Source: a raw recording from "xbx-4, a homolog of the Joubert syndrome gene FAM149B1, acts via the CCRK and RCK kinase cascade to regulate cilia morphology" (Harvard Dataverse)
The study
The authors examine XBX-4, the worm homolog of the Joubert syndrome protein FAM149B1, in sensory cilia. The deposit holds live GFP time-lapses of amphid, phasmid and AWA cilia in wild type and in dyf-18 mutants (DYF-18 is the worm CCRK kinase), with kymographs and particle velocities. All recordings were deposited, including those filed as not moving or discarded, so movement should not be assumed.

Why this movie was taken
It is one of several recordings of amphid cilia, in the head, of dyf-18 mutants. Grey is XBX-4::GFP, inferred from the file name to be expressed from the xbx-4 promoter; dendrites and tissue autofluorescence may also be in the field. Single plane, one channel, 512 x 512 px at 0.133 µm per pixel; 119 frames 0.302 s apart, 0 to 35.7 s. Each frame averages three raw frames taken about 0.1 s apart, which can blur fast motion. Contrast is fixed with gamma 0.5, bright spots may clip, and there is no bleach correction. The stack was probably motion-aligned, so shifting black edges and whole-image jumps or rotations may be artefacts. No stimulus is recorded; age, immobilisation and orientation are unknown.

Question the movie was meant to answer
Where is XBX-4::GFP in amphid cilia lacking normal DYF-18, and do any particles move along them, and if so how fast?

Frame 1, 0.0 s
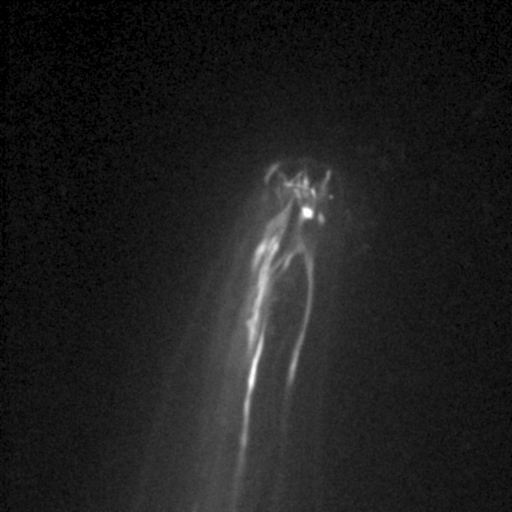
The amphids are paired sense organs in the worm's head: on each side, neurons send dendrites forward to the nose, where each ends in one or more cilia. Channel cilia are about 7 to 8 µm long in wild type and run through a pore built by glia. In other work, kinesin-II and OSM-3 carry intraflagellar transport (IFT) trains tipward at roughly 0.7 to 1.3 µm/s, and dynein returns them. DYF-18 is thought to act with the downstream kinase DYF-5 to restrain cilium length and keep IFT ordered. This recording asks whether XBX-4, without normal DYF-18, still enters cilia and travels there.

At the start, XBX-4::GFP labels two neurite bundles that converge on the nose. The signal continues tens of micrometres behind the tip, too far for cilia of normal length, so the long strands are most likely dendrites. The brighter patches just behind the nose, and the fainter cone tapering forward from them, are probably ciliary bases and amphid cilia. The short tangled processes at the tip could be distal segments or cilia of other nose neurons. One compact, very bright spot may be accumulated protein, but autofluorescence is possible. XBX-4 is therefore not confined to cilia here; a single frame cannot show whether any of it moves.

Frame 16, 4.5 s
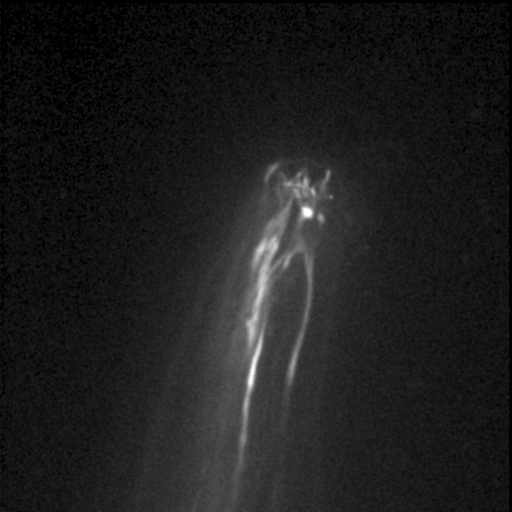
Most of the XBX-4::GFP stays where it was over these 4.5 s. The bright patches at the presumed ciliary bases, the cone running forward from them, the processes at the nose and the dendritic strands all keep their shape and relative brightness. An IFT train at wild-type speed would cover about 3 to 6 µm in this time, most of a channel cilium, so these large accumulations are not being carried as cargo at that rate. They are more likely held in place, or are pools whose molecules exchange without the pattern changing.

This does not show that transport is absent. Small trains carrying little XBX-4 could pass unseen against such a strong standing signal, especially where several cilia overlap in the cone. The cone spans roughly 7 µm from patch to nose, which fits the earlier reading of it as amphid cilia. The compact bright spot also stays put, which fits either trapped protein or autofluorescence.

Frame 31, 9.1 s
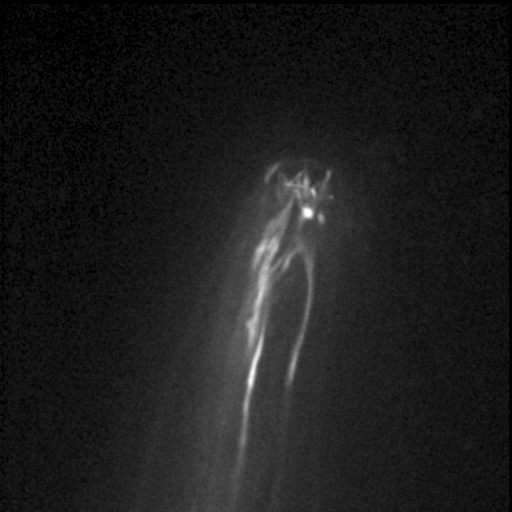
XBX-4::GFP keeps the same distribution for a second interval, so the dyf-18 mutant neurons hold a stable pattern of it for about 9 s. That is roughly the time an IFT train at wild-type speed needs to cross a whole channel cilium, yet no bright patch at the presumed ciliary bases has advanced into the cone, and no accumulation has built up or cleared near the nose. The large pools are therefore probably anchored, or held at steady state by balanced entry and exit.

The dendrites behave the same way: their brighter stretches stay in place, although cargo carried at about 1 µm/s would have shifted by several micrometres. These stretches may simply be where dendrites overlap or lie in focus. The slight dimming of some nose processes could be bleaching or focus drift, so it is not evidence that XBX-4 is leaving. Faint trains remain possible; a kymograph along single cilia would be needed to test for them.

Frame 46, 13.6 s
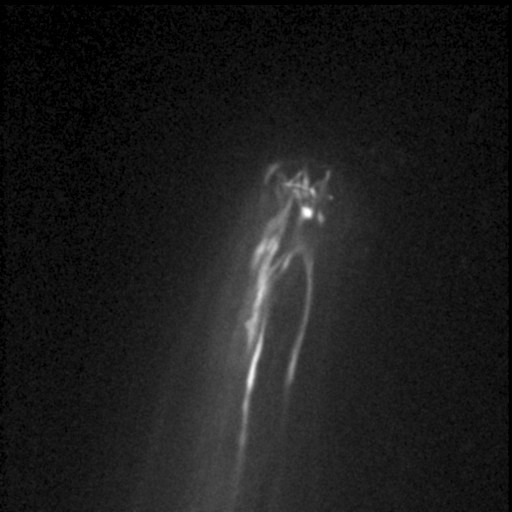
XBX-4::GFP again keeps its distribution in the dyf-18 mutant neurons. The presumed ciliary bases, the cone in front of them, the nose processes and both dendrite bundles hold their shape, and no spot can be followed moving toward or away from the nose. A bright train at wild-type speed would advance 4 to 6 µm in this interval, so the visible pools still do not behave like IFT cargo.

The stable pattern, now 13.6 s long, does not show that the molecules themselves are still. XBX-4 diffusing through the dendrites and cilia, or briefly binding at the bases, would give the same steady picture; photobleaching one patch and watching it recover could separate exchange from anchoring. The slight fading of the strands, clearest in the rear part of the thinner dendrite bundle, is probably bleaching or focus drift. Without a wild-type comparison, this stillness cannot be attributed to loss of DYF-18.

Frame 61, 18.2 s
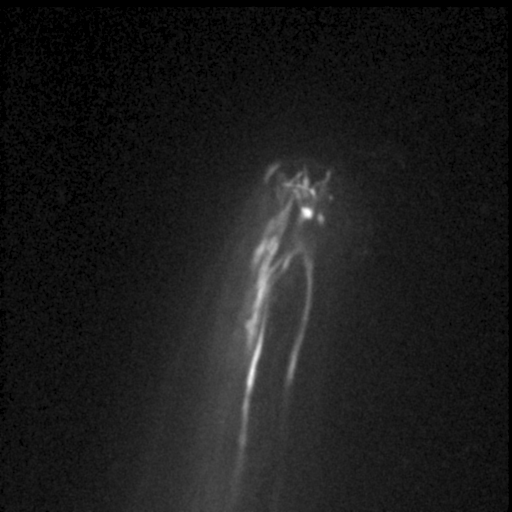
XBX-4::GFP remains in the same places in the dyf-18 mutant neurons, with no net redistribution over this interval. The head, or the alignment of the recording, makes several small jolts to and fro of about 0.1 µm, which displace the whole pattern sideways rather than along any one process. At wild-type speed, an IFT train would move about 0.4 to 1.2 µm between successive views less than a second apart, yet no spot can be followed along the presumed cilia or dendrites.

The steady cone suggests that XBX-4 is still present in amphid cilia, if that identification is right, so normal DYF-18 is not absolutely required for it to be there. The presumed ciliary bases stay brighter than most of the cone, and no growing pool appears toward its forward end. This gives no sign of the ciliary-tip build-up that can follow failed return transport, although overlap and focus could hide a small one. Since the start, the compact spot has lost about a fifth of its brightness, much as the bases and cone have. That fits GFP bleaching along with the rest, but clipping and focus make it weak evidence for what the spot is.

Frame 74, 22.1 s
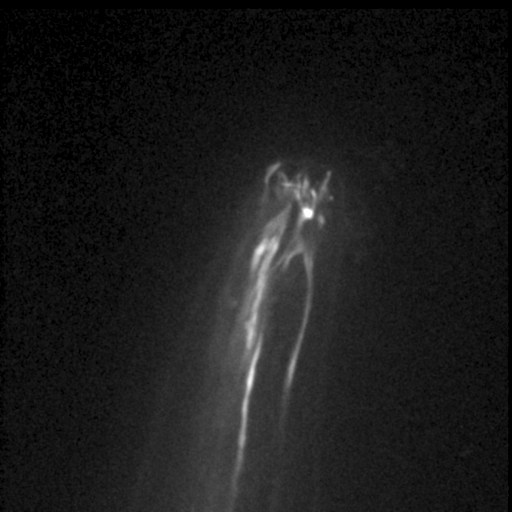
The head has probably shifted or tilted slightly through the focal plane, bringing different parts of the same neurons into view, rather than the neurons moving XBX-4. It goes in two steps, a small one near 19.3 s and a larger one in the last 0.3 s. Several distant structures change together: the outer patch at the presumed ciliary bases brightens, the outer curved nose process shows more of its length, and both dendrite bundles can be followed further back. The compact spot also brightens, and a faint bridge begins to show between it and the front of the thinner bundle. Meanwhile, the dendrite stretch just behind the bases and its link to the oblique processes dim. A single IFT train could not alter sites tens of micrometres apart at once, and no spot travels between them.

The changing dendrite brightness supports the earlier suggestion that bright stretches partly reflect focus. The thinner bundle's rear part becoming visible again also means its earlier fading was not bleaching alone. XBX-4 remains in the presumed amphid cilia, but this shift makes faint movement harder to judge, since a strand crossing the focal plane could mimic a moving particle.

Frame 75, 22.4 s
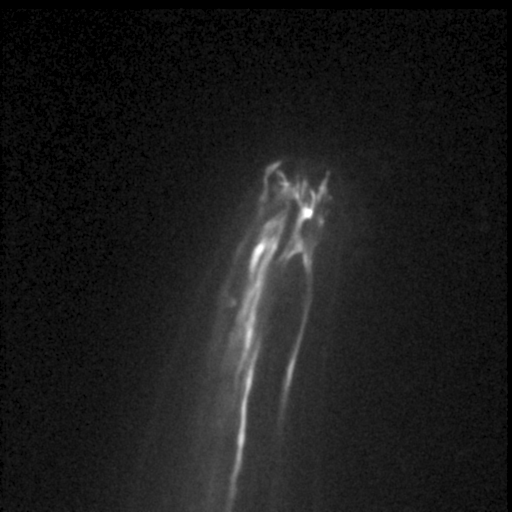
The head most likely keeps tilting or shifting through the focal plane, which reveals a second forward pathway for XBX-4. The front of the thinner bundle, joined by the oblique processes, now narrows into a labelled stalk about 5 µm long that reaches the compact spot, and two short processes run on from the spot to the nose. This resembles the cone on the other side and may hold the cilia of the second amphid. If so, the spot lies on presumed cilia, so accumulated XBX-4 or overlapping cilia become likelier than isolated autofluorescence.

Within 0.3 s, the thicker bundle also goes from two offset stretches to several overlapping parallel strands, and one base patch brightens as its neighbour dims slightly. An IFT train would move only about 0.2 to 0.4 µm in that time, whereas these changes span more than 15 µm. The parallel strands fit the many dendrites of an amphid bundle, although averaging raw frames during movement could double some of them.

The outer curved nose process now appears to continue backward as a faint strand beside the bundle. It may therefore be the ciliated end of a separate neuron, perhaps outer labial or cephalic. The small spot beside this strand was already faintly visible, so it is not an arriving particle.

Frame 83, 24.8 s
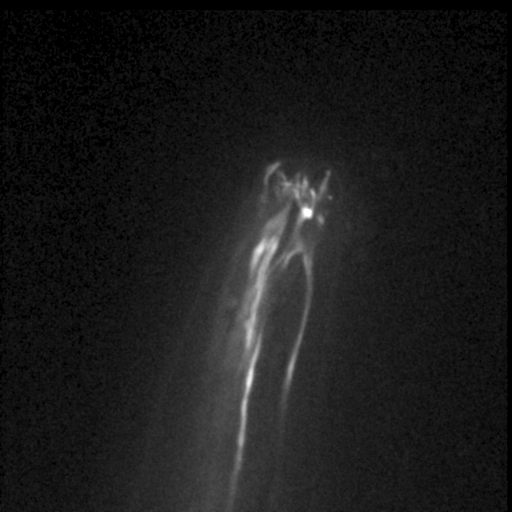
The head most likely settles partly back toward its earlier focal plane, so the neurons again show a different depth while their XBX-4 stays put. From 22.4 to 23.9 s the pattern barely changes. Within the next second, the thicker bundle returns from several parallel strands to two offset stretches, and the brightest presumed ciliary base dims as its neighbour becomes comparably bright. The faint lateral strand and its small spot fade together without sliding along the bundle. Such a reversal is expected from focus, not from bleaching or one-way delivery of cargo.

The parallel strands lasted about 1.5 s, so they are probably separate dendrites; the doubling by frame averaging suggested earlier now looks unlikely. Small spots near the nose sharpen in place, but none can be followed as a train. The cone still contains XBX-4, so its presence in the presumed amphid cilia survives the change of plane, while faint IFT remains untested.

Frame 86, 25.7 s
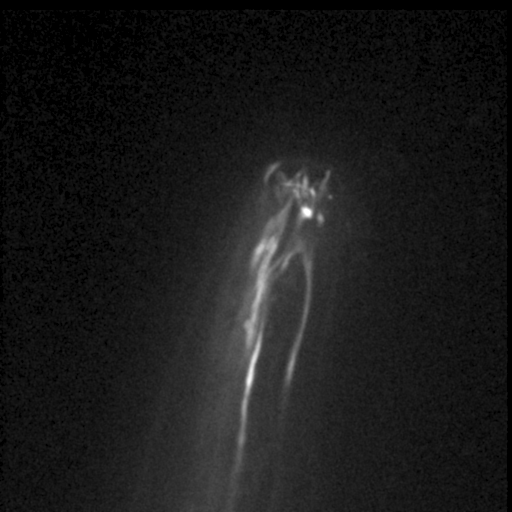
The head settles back to about the focal plane of the first 18 s, now more slowly, while the neurons keep their XBX-4 in place. Both dendrite bundles fade at the rear, the presumed ciliary bases dim and become more alike, and the outer curved nose process loses the faint part that ran backward from it. The stalk between the thinner bundle and the compact spot also fades from view. These losses occur together at sites tens of micrometres apart, which fits a change of depth better than XBX-4 leaving each site, although bleaching adds to the dimming.

The small knob on the side of the thicker bundle, about 10 µm behind the bases, becomes distinct again. It was there during the first 18 s and returns to the same place, whereas cargo at wild-type IFT speed would have moved many micrometres since then. It is therefore a standing structure, probably a dendritic swelling or part of a neighbouring dendrite. The cone stays labelled, and no train can be followed through it.

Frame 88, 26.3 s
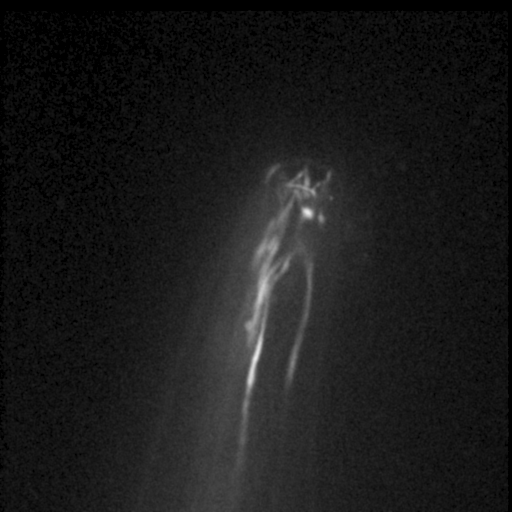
The neurons keep XBX-4 in place while the head probably moves on past its earlier focal plane, with a small sideways jump in the first half of this 0.6 s and further loss of focus in the second. The presumed ciliary bases, the cone and the rear of both dendrite bundles dim together, while a crossing process at the nose and the paired oblique processes sharpen. An IFT train at wild-type speed would cover only about 0.4 to 0.8 µm, so transport cannot explain changes this widespread.

The new plane helps separate the dendrites. The rear stretch of the thicker bundle now continues forward as a thin strand beside the front stretch, so the two offset stretches are probably different, overlapping dendrites. The oblique processes look less joined to the thinner bundle because their front ends are leaving focus, while their rear ends sharpen against the thicker bundle. The compact spot also dims and softens in place, consistent with defocus. The lateral knob does not slide, and no train is traceable in the cone.

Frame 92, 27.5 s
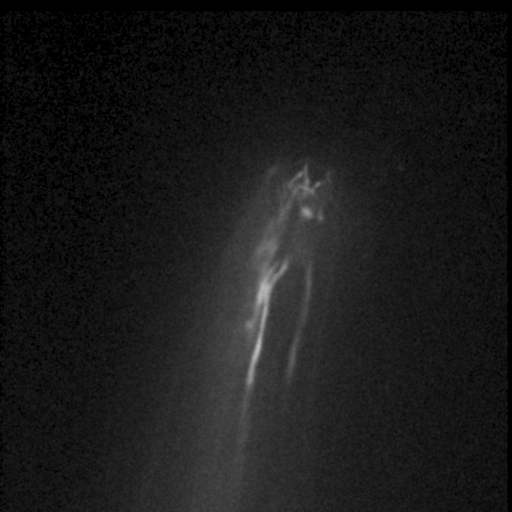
The head most likely continues through the focal plane in the same direction, so the neurons show a deeper or shallower slice while their XBX-4 stays in place. The presumed ciliary bases, the cone, the thinner dendrite bundle and the compact spot dim gradually, most clearly toward the end, and the bases blur into haze. The paired oblique processes meanwhile stay sharp, so neither bleaching alone nor wholesale loss of XBX-4 explains the pattern.

This plane clarifies the wiring: the rear strand of the thicker bundle now runs unbroken to the bright junction where the two oblique processes begin. In this plane their front ends fade, but at 22.4 s those ends were sharp where they met the front of the thinner bundle. The oblique processes are therefore probably neurites that leave the thicker bundle and slope through depth toward the thinner bundle's forward stalk, so some dendrites in the thicker bundle may serve that second cone. No particle can be followed along them, and the blurred cone makes this a poor interval for judging IFT.

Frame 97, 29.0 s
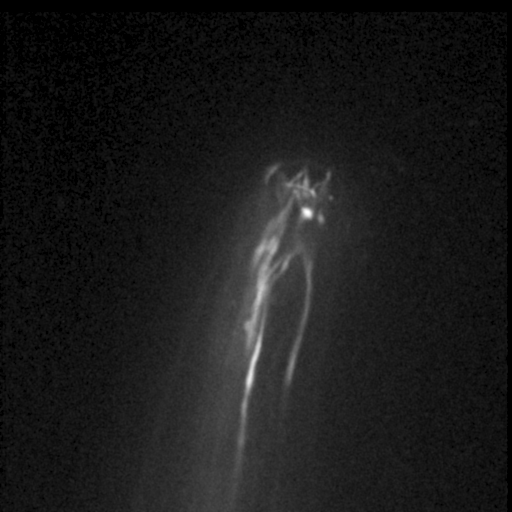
The head most likely reaches the far end of its movement through the focal plane near 28.1 to 28.4 s, then returns, so the neurons bring the same XBX-4 pools back into view. The presumed ciliary bases, cone, thinner bundle and compact spot blur further until then, begin to recover, and sharpen abruptly between 28.7 and 29.0 s. An IFT train would cover only about 0.2 to 0.4 µm in that last step, so cargo delivery cannot refill all these sites. Their recovery in place shows that the earlier dimming was mostly defocus, not bleaching or lost XBX-4. Residual muscle activity in an incompletely immobilised worm could drive this, but that is a guess.

The oblique processes again reach the front of the thinner bundle while still joining the thicker one. Both joins in one view fit neurites that slope between the two at changing depth, although overlap in projection cannot be excluded. The cone is labelled and readable again, but no train can be followed.

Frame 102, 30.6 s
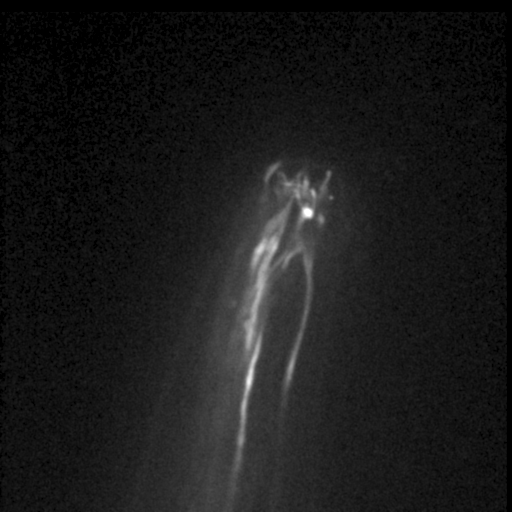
The head most likely keeps moving in the same direction, quickly until about 29.3 s and then slowly, and the neurons show nearly the same XBX-4 layout as just before the excursion. The presumed ciliary bases separate more clearly as the outer one brightens, the outer curved nose process shows more of its length, and the compact spot sharpens in place. The crossing process at the nose fades over the same period. That a familiar pattern returns argues that the excursion moved the head, not the protein.

In the thicker bundle, the thin strand running forward beside the front stretch fades, leaving two offset stretches again. This supports the idea that they are different dendrites at different depths. The oblique processes keep their link to the thinner bundle while the link to the thicker one thins, as expected if their rear ends lie in the plane now leaving focus.

An IFT train would cover about 1 to 2 µm here, but no spot can be followed along the cone, and the lateral knob softens without sliding.

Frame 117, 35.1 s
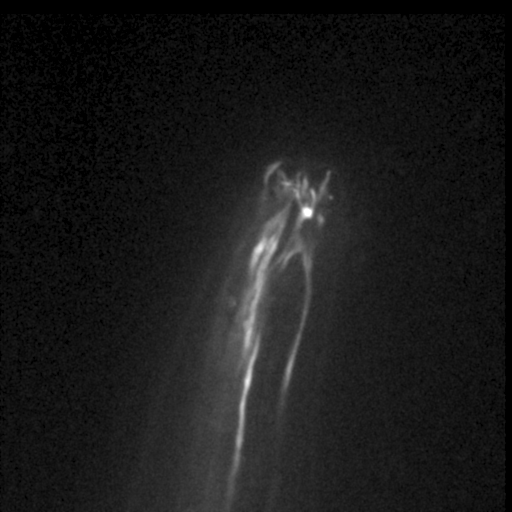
The head is now mostly still, so the neurons again show a steady XBX-4::GFP pattern, interrupted by two sideways steps of about 0.1 µm near 30.9 and 33.6 s. The faint spot beside the thicker bundle becomes clearer in place, the outer curved nose process is clearer, and the lateral knob blends into the bundle. The stalk from the front of the thinner bundle to the compact spot is faintly visible. The oblique processes still run between the two bundles, and their faint joins at either end vary too little to add to the depth reading.

A wild-type-speed IFT train would cover 3 to 6 µm here, yet no spot can be followed along the cone, and the presumed ciliary bases neither empty nor spread forward. In this dyf-18 mutant, XBX-4 therefore appears to occupy dendrites, presumed bases and presumed amphid cilia as standing pools. Their molecules may still exchange, and faint trains hidden among overlapping cilia remain possible, so no particle speed can be read by eye.

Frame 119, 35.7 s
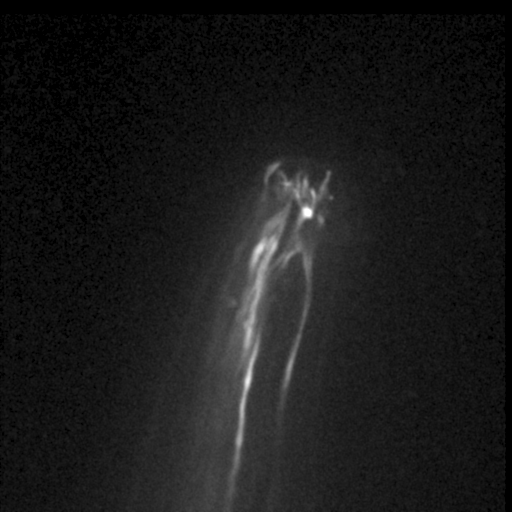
The neurons end the recording with XBX-4::GFP in the same standing pools, and nothing changes visibly. In these last 0.6 s a wild-type-speed IFT train would cover only about 0.4 to 0.8 µm, so the interval alone says little about transport. The presumed ciliary bases, cone, nose processes and compact spot keep their places, and the oblique processes still run between the two bundles.

Across 35.7 s, XBX-4 is found in dendrites, presumed bases and presumed amphid cilia of this dyf-18 mutant, and the second forward pathway, from the thinner bundle through the stalk to the compact spot, carries it too. No particle is traceable by eye. This means that bright, wild-type-like trains of XBX-4 are not evident here, not that its molecules are still: faint trains, diffusion and exchange within the pools all remain possible. Any effect of losing DYF-18 would need a comparison with wild type.

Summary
Amphid neurons send dendrites to the nose, where their endings grow cilia supplied by IFT. In this dyf-18 mutant, XBX-4::GFP fills two dendrite bundles, concentrates in patches that are probably ciliary bases, and continues more faintly into a cone of 7 to 8 µm, probably overlapping amphid cilia. From 0 to 18.2 s these pools stay in place and fade together by roughly a fifth, mostly bleaching, although a wild-type-speed IFT train could cross a channel cilium more than once. At about 22 s the head probably tilts through the focal plane, exposing parallel dendrites and a stalk that carries XBX-4 from the thinner bundle to the compact bright spot, perhaps the second amphid's cilia. From 24 s it swings back, passes its starting depth near 25.7 s, blurs most near 28.1 to 28.4 s, and returns by 29.0 s.

The layouts at 25.7 and 29.0 s closely match that at 18.2 s, while the end, at 35.7 s, lies nearer the 24.8 s view. The neurons are thus seen along a range of depths, with the same XBX-4 pools returning each time. Such reversals argue against redistribution of XBX-4. The pools may be anchored, or steady while molecules exchange.

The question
The movie answers the question partly. XBX-4::GFP is in dendrites, is brighter at presumed ciliary bases, and is present in the presumed amphid cilia; 0.0, 18.2 and 35.7 s show this best, and 22.4 s shows the second pathway. Without a base or ciliary marker, those identifications rest on anatomy. Kymographs along the cone and dendrites over the steadiest 13 s show no particle that stands out from noise, so I can give no speed. Test particles added to the cone at 0.7 µm/s were recovered when they reached about 10% of the standing signal, but not at 5%. Fainter trains, or trains hidden by overlap, are therefore not excluded, and later intervals are weakened by focal shifts. Two wild-type recordings also show XBX-4 in dendrites and at the nose, so its presence in dendrites is not peculiar to dyf-18. Whether losing DYF-18 changes amount or movement needs matched wild-type recordings and single-cilium kymographs.

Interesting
1. XBX-4::GFP extends far back in the dendrites and is enriched at presumed bases. It might act or wait there before ciliary entry, or the transgene may be overexpressed. In other work XBX-4 regulates DYF-18, and loss of DYF-18 lengthens cilia [PMC9391949]. The distribution is clear; its meaning is uncertain. Endogenously tagged XBX-4 with a transition-zone marker, plus photobleaching recovery at the bases, would test this.

2. The compact, very bright spot stays in place throughout. At 22.4 to 23.9 s it lies where a labelled stalk from the thinner bundle meets two short nose processes. That makes trapped XBX-4, or cilia overlapping at a pore, likelier than isolated autofluorescence, but does not settle it. Non-transgenic worms, spectral imaging and a membrane marker would help.

3. The oblique processes come into focus in sequence from the thicker bundle's rear strand to the front of the thinner bundle, so they are probably neurites sloping between them, and the two bundles are not simply one per amphid. The outer curved nose process seems to continue backward beside the thicker bundle, best from 22.4 to 23.9 s, and may belong to an outer labial or cephalic neuron. I am moderately confident of both; cell-specific markers and z-stacks would trace them.

